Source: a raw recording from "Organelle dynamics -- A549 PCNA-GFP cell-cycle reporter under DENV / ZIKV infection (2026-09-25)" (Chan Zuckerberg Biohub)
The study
A549 human lung adenocarcinoma cells, endogenously tagged with PCNA-GFP, were left uninfected (well C2) or infected with dengue (C3) or Zika virus (C4), both at MOI 5, with 33 fields filmed per condition. The collection pairs label-free imaging with organelle or cell-cycle markers during infection.

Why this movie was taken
It is one dengue field of many, not chosen for what it shows, and may be uneventful. Left: fluorescence, white = PCNA-GFP, a reporter of DNA replication foci in S phase. Right: label-free phase of the same field, one plane. No channel reports which cells are infected. 91 frames, 30 min apart, from 3 to 48 h after infection; infection precedes the first frame. 0.227 µm per pixel in the file (1194 by 832 pixels, both panels). Fluorescence is the archive's projection, which may not span the cells' whole depth, reduced in size, with gamma 0.55 and fixed contrast; the brightest parts can saturate. Bleaching, drift and focus are uncorrected. Machine-predicted channels are not shown. Fields of one well can overlap, so they are not independent replicates.

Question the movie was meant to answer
Do PCNA signal and pattern, cell division, and cell number and shape change over 3 to 48 h after dengue virus exposure, and if so when and in which cells?

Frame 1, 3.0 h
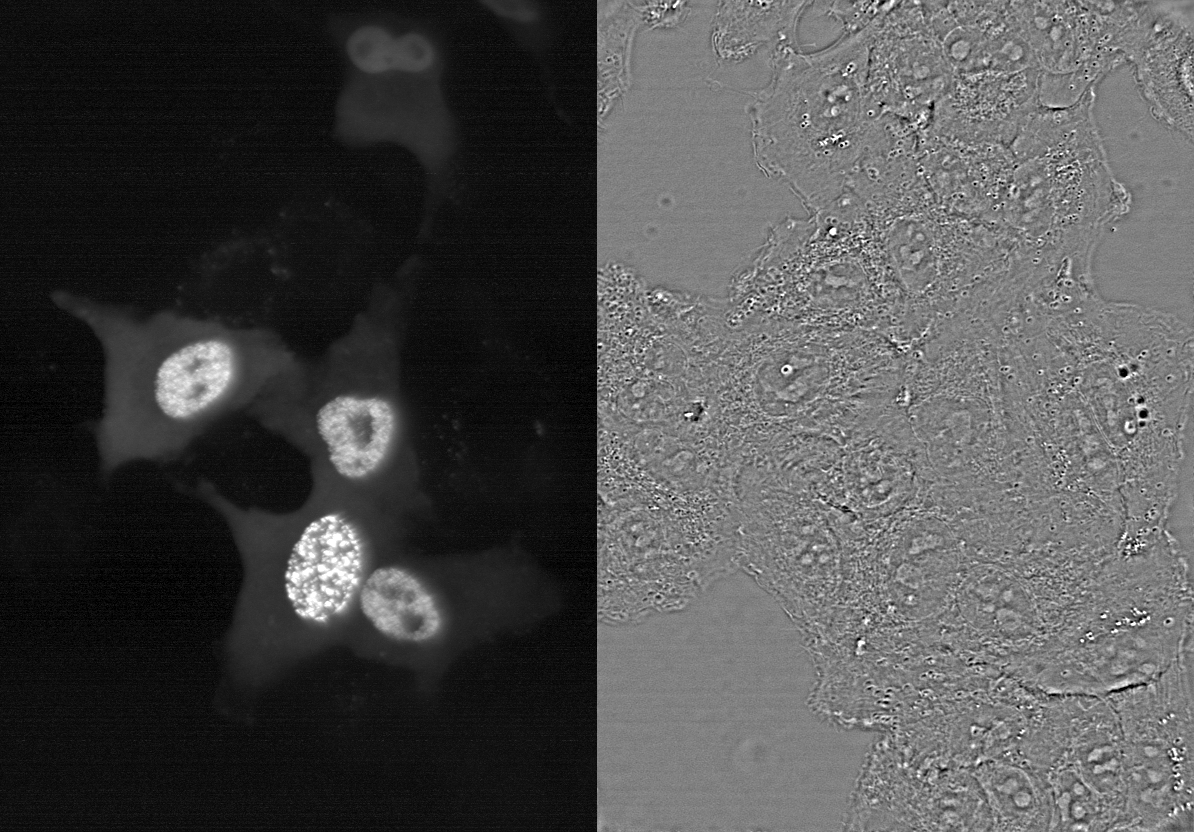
These A549 lung carcinoma cells form a flat, partly open epithelial sheet, and label-free contrast shows their nuclei, nucleoli and granular cytoplasm. PCNA is the sliding clamp that holds DNA polymerase on its template. In other cell types it is fairly even through the nucleus in G1 and G2, then gathers into many fine foci in early S and fewer, larger ones later. Dengue is an RNA virus that replicates on ER membranes, so it does not need the host's DNA synthesis; the experiment asks whether exposure nonetheless alters cycling, division or survival.

At 3 h, probably while virus is entering and beginning translation, most cells look spread and attached. Only a minority have detectable PCNA-GFP, so cell-cycle readout is limited to them. The brightest nucleus is packed with coarse, intense foci, placing that cell firmly in S phase, probably mid-S or later. Its three bright neighbours have finer, mottled PCNA excluded from the nucleoli, which could be early S but is harder to separate from G1 or G2 in one frame. A dimmer cell above has one constricted nucleus, two lobes joined without a gap, with no foci and relatively much PCNA in its cytoplasm: outside S phase, and perhaps in G1 after a recent division. The differences suggest asynchronous cycling, and none can yet be attributed to dengue.

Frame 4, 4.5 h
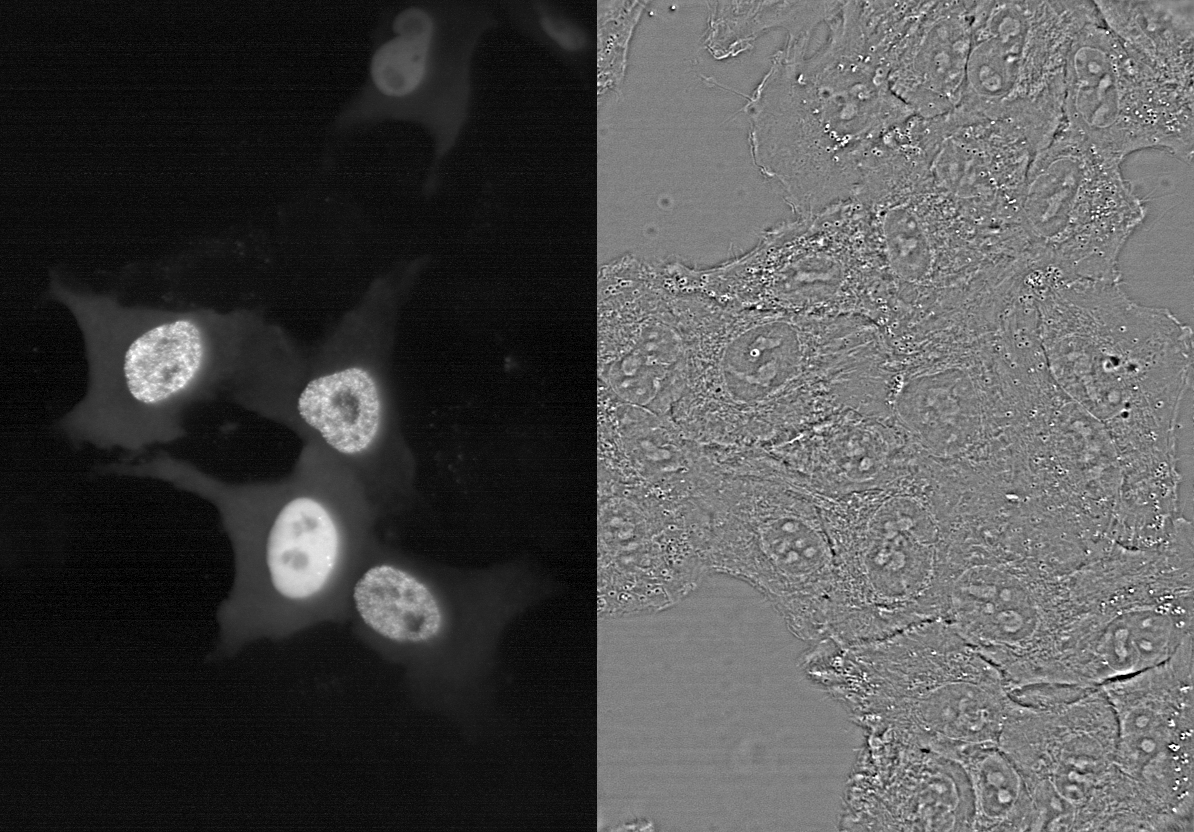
The brightest cell finishes replicating its genome and passes from late S phase into G2. Its PCNA gathered into fewer, larger clumps by 3.5 h, as expected when late-replicating heterochromatin is copied. By 4.0 h almost all the clumps had dispersed, leaving a few small foci, mostly near the nuclear edge, and at 4.5 h only faint traces remain. The nucleus stays bright, with dark nucleoli, so the clamp has probably been unloaded from DNA as the last forks terminated (in other human cells, by the ATAD5 complex) rather than degraded. This places its 3 h pattern in late S.

Its three neighbours sharpen from mottled to distinctly granular PCNA, which strengthens the early-S reading and suggests active, advancing replication. The dim cell's paired nuclear lobes shift and reorient but stay free of foci, so it still appears to be outside S phase.

No labelled cell divides or rounds up. S phase can therefore be completed after dengue exposure, though whether these particular cells are infected is unknown.

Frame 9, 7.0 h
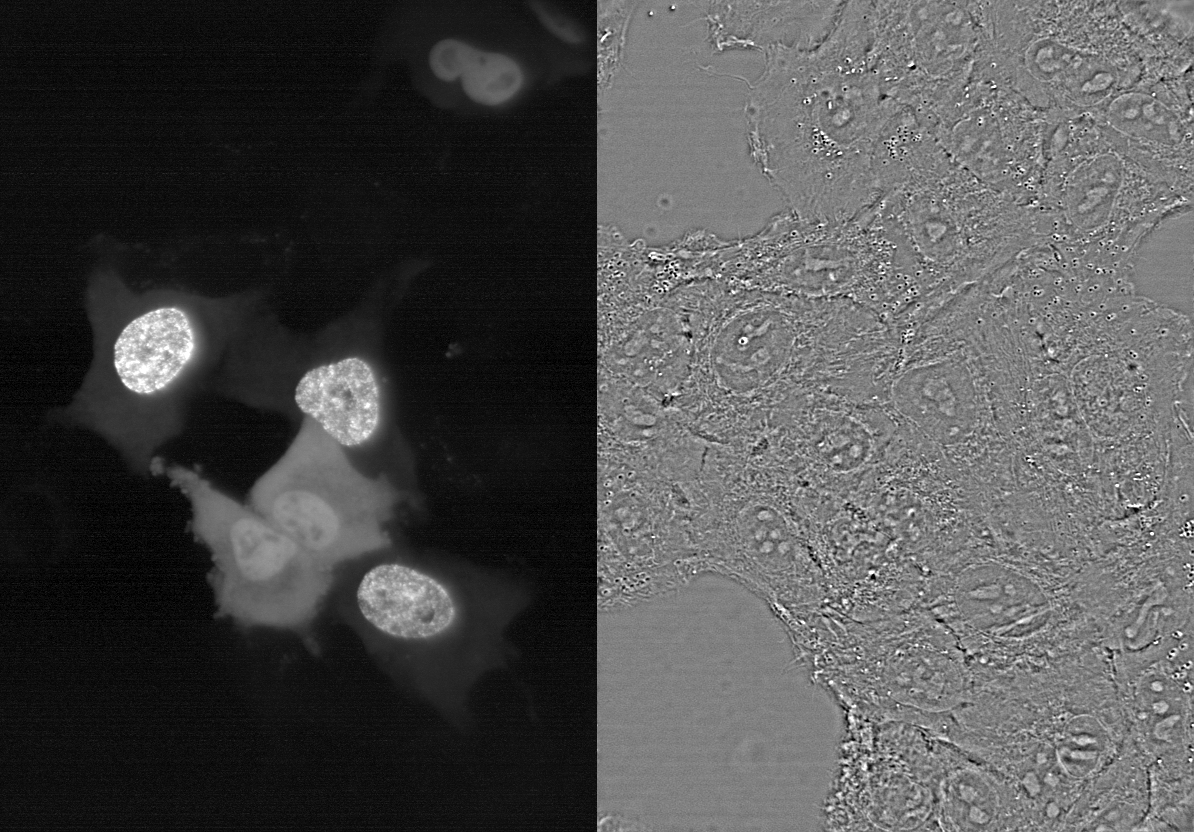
The cell that had just left S phase goes through mitosis and divides in two. At 5.0 h its nucleus is smaller and its edges are drawing in, suggesting mitotic entry. By 5.5 h it is a sphere with PCNA spread throughout, so the nuclear envelope has broken down and the clamp pool has mixed with the cytoplasm. At 6.0 h two daughters are already flattening. Their nuclei stand out by 6.5 h with nucleoli visible, as re-formed envelopes import PCNA. Much remains cytoplasmic at 7.0 h and no foci form, fitting early G1. Only about 1 to 2 h separated loss of most foci from envelope breakdown. Six uninfected cells from this experiment took about 1.5 to 5 h, so this G2 is brief but at the edge of the normal range; one cell cannot link that to dengue.

The three neighbours brighten and their foci become more distinct, most clearly in the upper-left cell, so S phase is probably advancing. The dim cell's nuclear lobes reorient but remain focus-free. Cytokinesis can therefore succeed here after exposure, though this cell's infection status is unknown.

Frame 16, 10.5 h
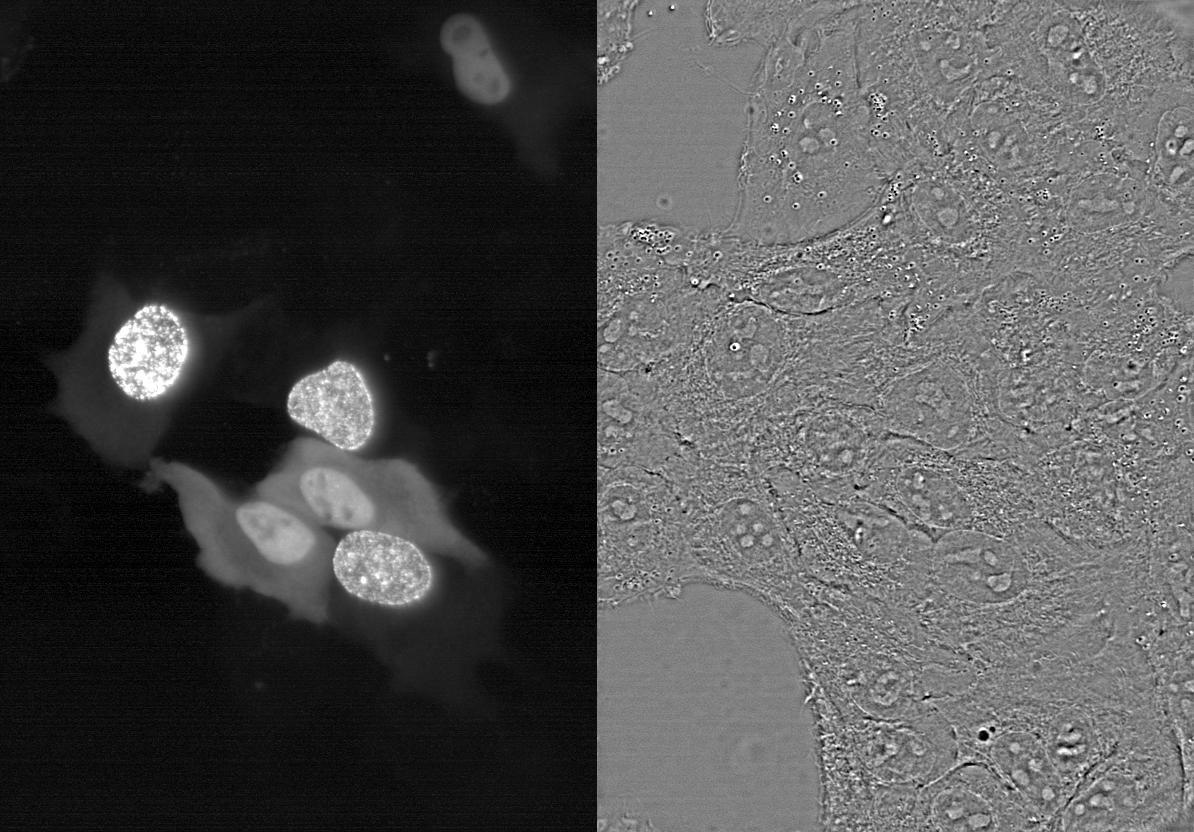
The three replicating neighbours move deeper into S phase, apparently at different rates. The upper-left cell leads: its dense PCNA foci brighten and coarsen into large clumps by 10.0-10.5 h, approaching the late-S pattern. The other two gain foci along the nuclear rim, and the lower-right cell's dark nucleolar areas become less distinct. This fits mid-S, when fork clusters shift to peripheral and perinucleolar heterochromatin.

The two daughters spread, and their nuclei enlarge and brighten against the cytoplasm, consistent with continued PCNA import. They remain focus-free about 4.5 h after division, so both still appear to be in G1.

A cell without detectable PCNA-GFP rounds up by 7.5 h, shows a bar-like metaphase plate at 8.0 h and has respread by 9.0 h, probably after dividing, though its daughters cannot be securely identified. Replication and mitotic entry therefore continue here to 10.5 h, but the infection status of these cells remains unknown.

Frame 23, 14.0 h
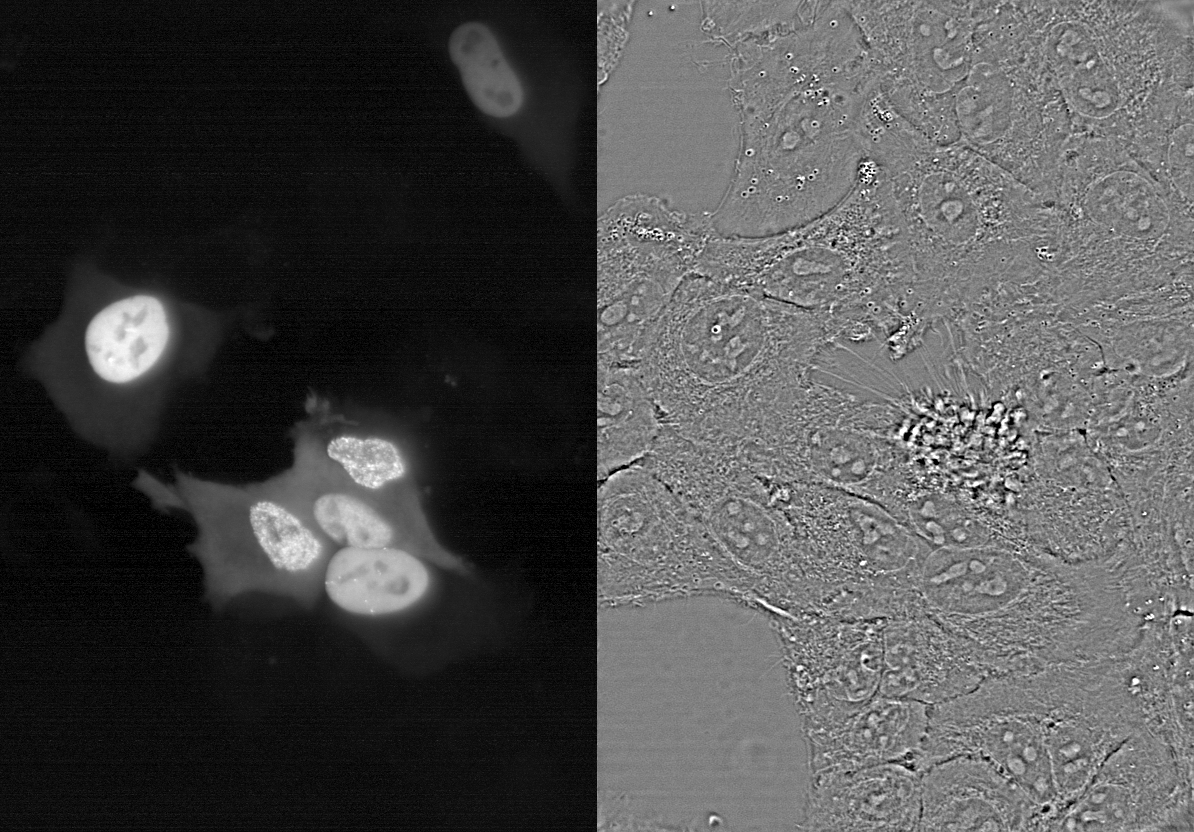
One replicating cell collapses and probably dies, while its two S-phase neighbours finish copying their DNA. The triangular-nucleus cell loses its PCNA foci between 11.0 and 12.0 h without first forming the large clumps of late S, stays nearly smooth to 13.0 h, then regains fine granularity at 13.5 h. By 14.0 h its nucleus is shrunken and its body is a blebbing mass trailing retraction fibres. Persisting nuclear PCNA argues against mitotic rounding, so apoptosis following stalled replication is plausible, but dengue as the cause is unproven.

The upper-left cell unloads its clumped PCNA between 12.5 and 13.0 h, and the lower-right cell between 13.5 and 14.0 h, both apparently entering G2.

The daughters gain foci from 11.0-11.5 h, about 5 h after division, much like an uninfected pair that took about 4.5 h, so G1 was ordinary here. One daughter's pattern fades again by 14.0 h, so its progress is uncertain. Near the lower gap, a PCNA-negative cell rounds at 12.0 h and is replaced by flattened, paired nuclei, probably a completed division; a second, below it, is a sphere at 12.5 h and respread by 13.0 h, probably dividing too.

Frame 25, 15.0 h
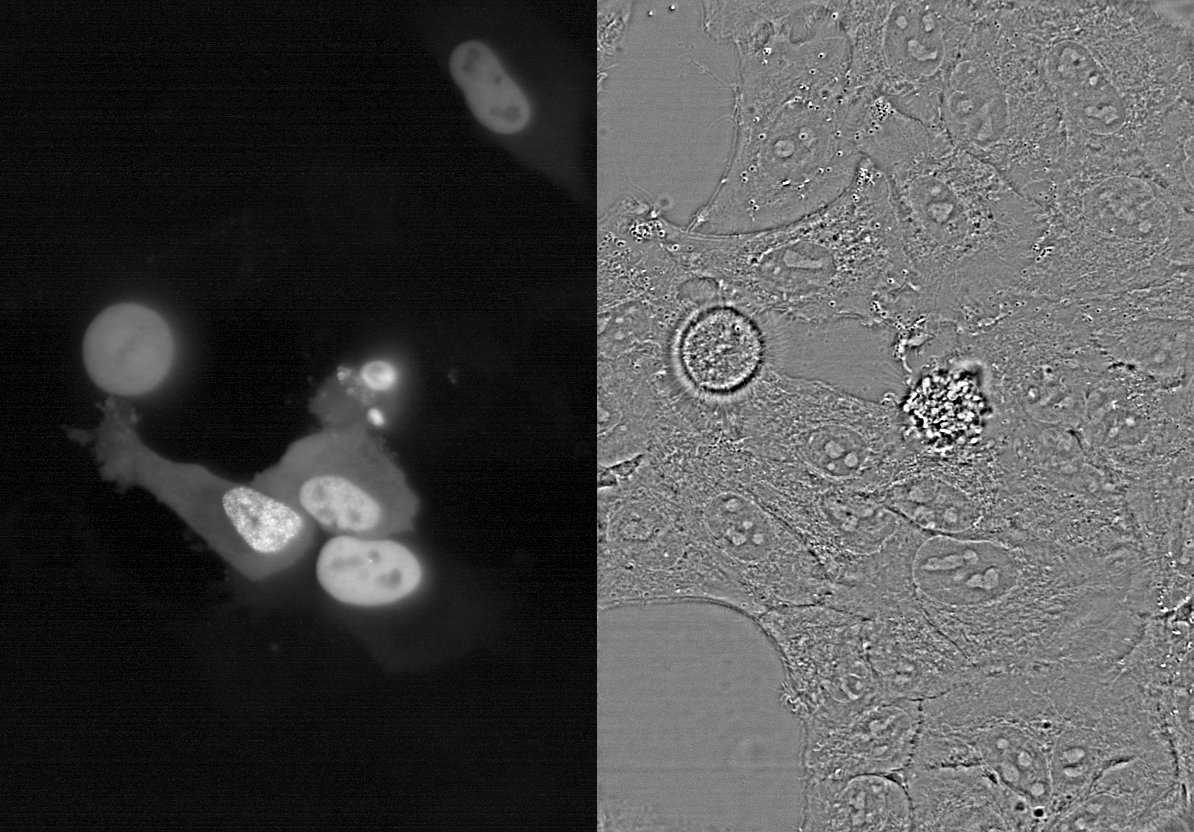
The upper-left cell enters mitosis, while the collapsed neighbour completes an apoptosis-like death. By 14.5 h the dividing cell's nuclear envelope has broken down: PCNA fills a body still tethered by retraction fibres. At 15.0 h it is a smooth sphere with a faint bar across it, probably chromosomes aligning at metaphase. About 1 to 2 h separated its loss of S-phase foci from envelope breakdown, a second brief apparent G2. Uninfected cells of this experiment took about 1.5 to 5 h, so it overlaps the normal range and nothing here ties it to dengue.

The dying cell's nucleus breaks into bright rounded bodies by 14.5 h, with fewer, compact ones remaining at 15.0 h. Together with persistent blebbing, this strengthens the apoptosis reading, though its trigger remains unknown.

One daughter keeps dense replication foci, but the other stays nearly smooth with only weak mottling, so its replication has slowed or paused soon after it began. The lower-right cell loses nearly all its residual foci, supporting G2.

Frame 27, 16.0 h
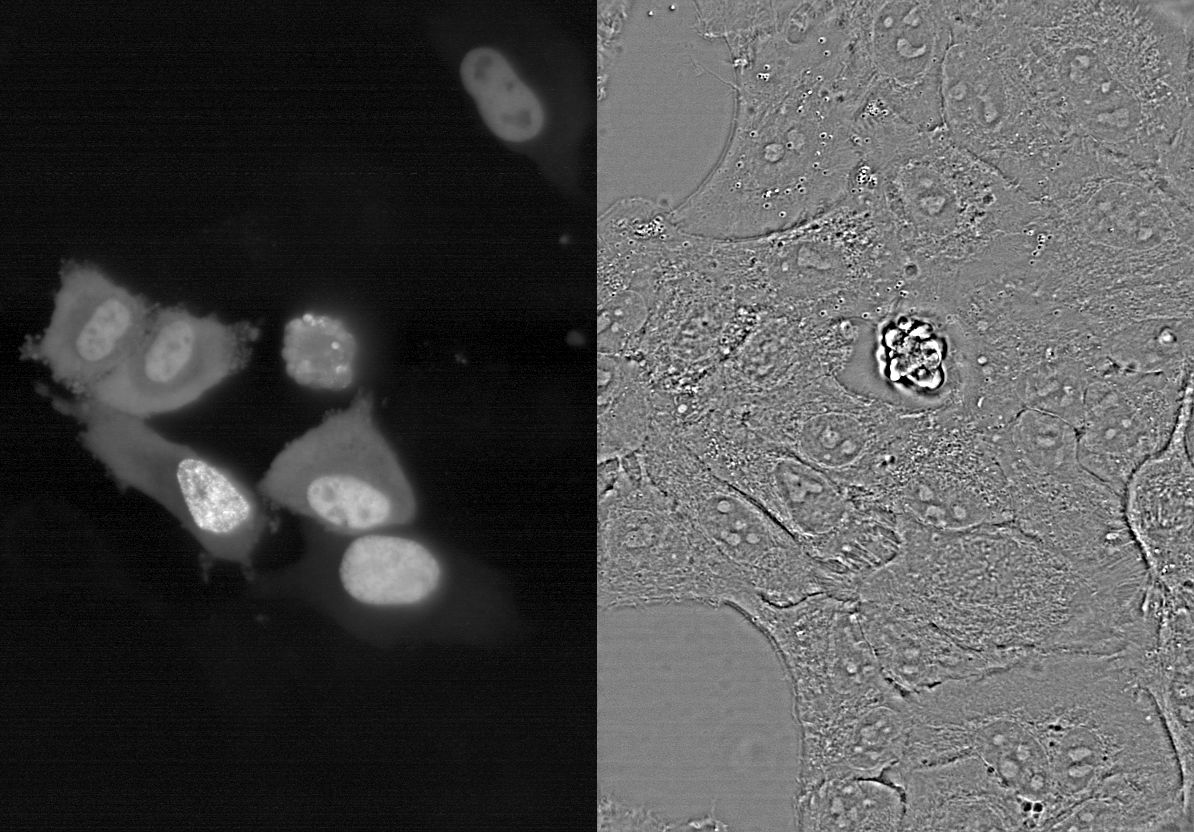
The upper-left cell completes mitosis, and the lower-right cell appears to enter prophase. The aligned cell at 15.0 h has become two daughters by 15.5 h, so anaphase and most of cleavage took under 30 min. Their blebbing edges fit cortical remodelling during respreading. Their nuclei are barely brighter than the cytoplasm at first, but by 16.0 h they stand out with dark nucleoli and no clear foci, as expected when re-formed envelopes import PCNA in early G1.

The lower-right cell keeps its nucleoli and loses its last focus by 15.5 h. At 16.0 h its nucleoli have vanished and its more compact nucleus is mottled, suggesting nucleolar disassembly and chromosome condensation. PCNA remains nuclear, so the envelope is probably still intact. This would be a third short apparent G2.

The dying cell loses its large bright bodies and becomes a dim, coarsely blebbed remnant, consistent with continuing apoptotic breakdown. One older daughter remains densely focal; its sister is smoother, so its S-phase progress is still uncertain.

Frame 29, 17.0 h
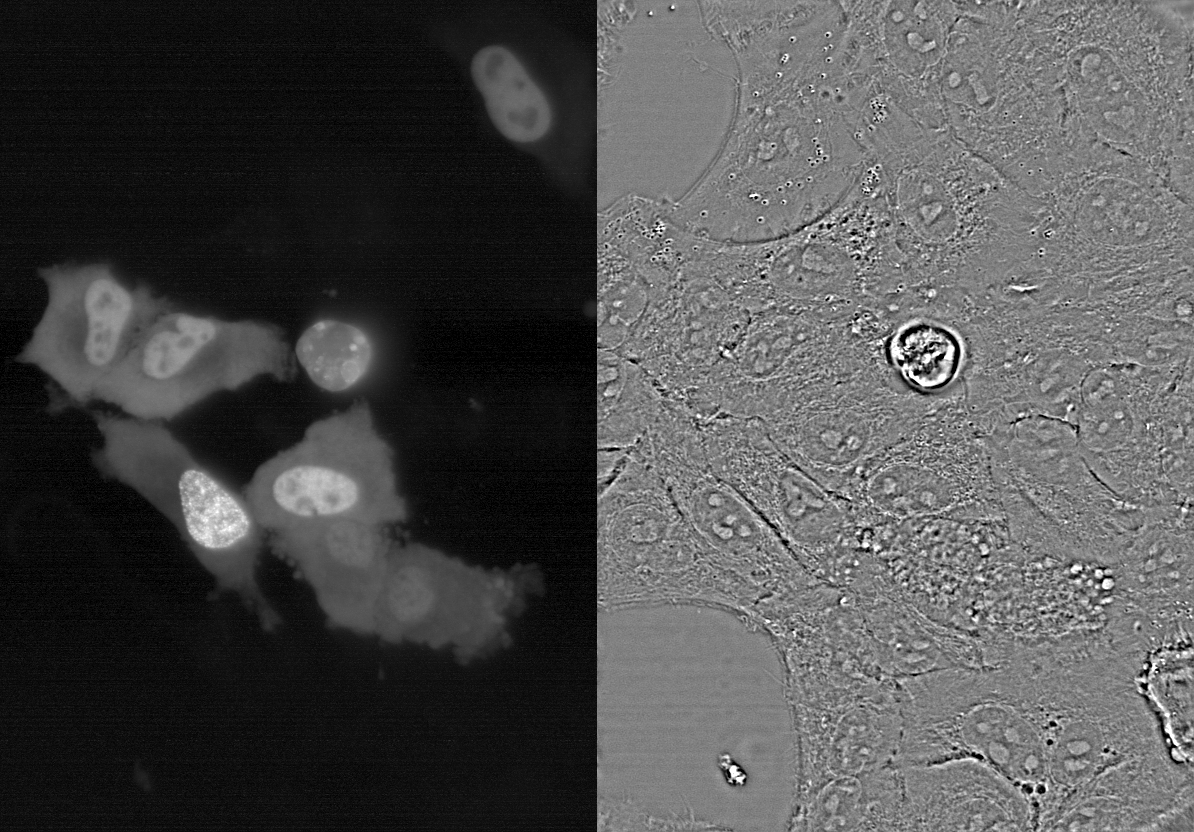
The lower-right cell completes mitosis, confirming the prophase reading. By 16.5 h its nuclear envelope has broken down, releasing PCNA through the cell, and two parallel PCNA-poor bars mark separating chromosome sets in anaphase. Envelope breakdown, alignment and segregation onset therefore all took under 30 min. By 17.0 h two blebbing daughters are spreading, their nuclei still barely brighter than the cytoplasm because PCNA import has just begun. Between 2 and 3 h separated loss of most S-phase foci from envelope breakdown. All three followed S-to-M transitions, at about 1 to 3 h, have thus been brief and ended in division. They sit at the short end of the 1.5 to 5 h seen in uninfected cells, with no sign of G2 arrest, though infection remains unscored.

The upper-left daughters keep spreading and their nucleoli grow prominent without foci, fitting G1. One older daughter remains densely focal; its sister shows only weak mottling, so its S phase remains uncertain.

The dying remnant loses its blebs and becomes a smooth sphere, perhaps swelling toward secondary necrosis, but retained PCNA-GFP argues against complete lysis.

